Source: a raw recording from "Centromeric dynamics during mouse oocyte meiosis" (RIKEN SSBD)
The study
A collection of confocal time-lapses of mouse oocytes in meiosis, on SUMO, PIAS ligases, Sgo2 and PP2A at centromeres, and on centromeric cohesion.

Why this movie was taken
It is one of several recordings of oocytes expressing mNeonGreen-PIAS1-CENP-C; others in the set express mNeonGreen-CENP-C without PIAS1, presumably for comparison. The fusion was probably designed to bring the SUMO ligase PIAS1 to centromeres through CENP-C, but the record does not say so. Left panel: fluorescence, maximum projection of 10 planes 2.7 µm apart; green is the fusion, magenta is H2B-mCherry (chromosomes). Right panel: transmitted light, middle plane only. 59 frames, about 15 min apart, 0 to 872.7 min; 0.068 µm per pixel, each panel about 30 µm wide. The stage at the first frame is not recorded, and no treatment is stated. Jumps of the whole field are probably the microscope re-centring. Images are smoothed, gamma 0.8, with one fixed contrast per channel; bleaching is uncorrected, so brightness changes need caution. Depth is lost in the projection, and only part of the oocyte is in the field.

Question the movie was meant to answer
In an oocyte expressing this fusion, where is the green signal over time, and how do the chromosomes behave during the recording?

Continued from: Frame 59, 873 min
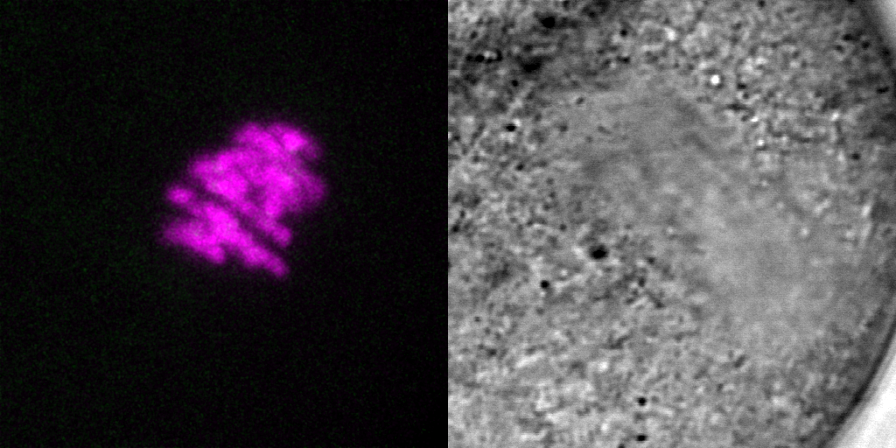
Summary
This mouse oocyte starts in prophase I arrest, its decondensed bivalents clustered around nucleoli in an intact germinal vesicle. The envelope breaks down between 15 and 30 min, presumably through CDK1. The chromatin condenses and centromere clusters disperse by 45 min, then bivalents spread to at least 28 µm by 75 min. By 166 min most outlying centromeres face inward, and from about 196 min many bivalents stretch along a shared axis, with centromeres at opposite ends. This fits a bipolar spindle pulling against crossovers and arm cohesin, though no marker shows microtubules. Bivalents form a band by 241 min, but some leave and rejoin it until 406 min. Homologues separate by 421 min, presumably after separase cuts arm cohesin. Without re-forming a nucleus, one set packs together, disperses around 497 min and forms a second plate by 572 min; which anaphase set this is cannot be followed through the change of view. Many of its chromosomes look like dyads, suggesting that centromeric cohesion survives. The plate persists for about 300 min to the end, fitting metaphase II arrest, while a large partner compartment, probably the first polar body, holds the other set.

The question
The movie answers partly. PIAS1-CENP-C is in clustered centromeric foci at 0 min, in smaller foci at bivalent ends by 211 min, and still there at 406 min. Weak arm signal seen early fades; CENP-C-only oocytes show it too, so it does not require PIAS1. At anaphase (421 min) foci lead many chromosomes poleward. They weaken by 542 min, are barely visible at 647 min and are not clear at 873 min. Two other fusion oocytes also lose their foci by meiosis II, whereas two CENP-C-only oocytes keep about a third of their peak focus contrast. That makes bleaching alone less likely, but loss, dilution and expression level cannot be separated. The chromosomes condense, congress unsteadily, separate as homologues and form a lasting second plate (572–873 min). Accurate segregation, intact cohesion in every dyad and any effect of targeted PIAS1 remain unproven, because chromosomes overlap or leave the field.

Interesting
1. The oocyte enters anaphase I within 15 min of an unsettled plate (406–421 min). Its checkpoint may tolerate a few poorly attached bivalents, as reported in other mouse oocytes [PMC3898714], although another study finds that one bivalent can inhibit division [PMC3220673]; or they may have aligned unseen. A CENP-C-only oocyte also carries off-plate bivalents in late metaphase I, so this is not specific to the fusion. The sequence is clear, the cause uncertain. Test: image kinetochores and Mad2 every 2 min against CENP-C-only oocytes, then count chromosomes at metaphase II.

2. The partner compartment is at least 30 µm wide, yet its edge curves on a radius of about 15–20 µm against about 29 µm for the oocyte surface at 873 min. The division was therefore probably unequal but gave a large polar body. A second fusion oocyte extrudes one about 30 µm long and 14–19 µm deep, so flattening may add to the width. In other mouse oocytes, polar bodies are larger when the spindle fails to migrate and protrude after anaphase onset [PMC6168559]. Test: image whole oocytes with membrane, actin and spindle markers, with controls.

3. One bivalent forms a rod about 7 µm long with centromeres at both ends by 75 min, before visible bi-orientation of the others, and keeps that length to 226 min. A distal crossover joining homologues end to end, or early opposing attachment, could explain it. Similar long bivalents, some curved, occur early in CENP-C-only oocytes, so it is probably not an effect of PIAS1. Test: depolymerise microtubules and see whether the rod shortens, while marking crossover sites.

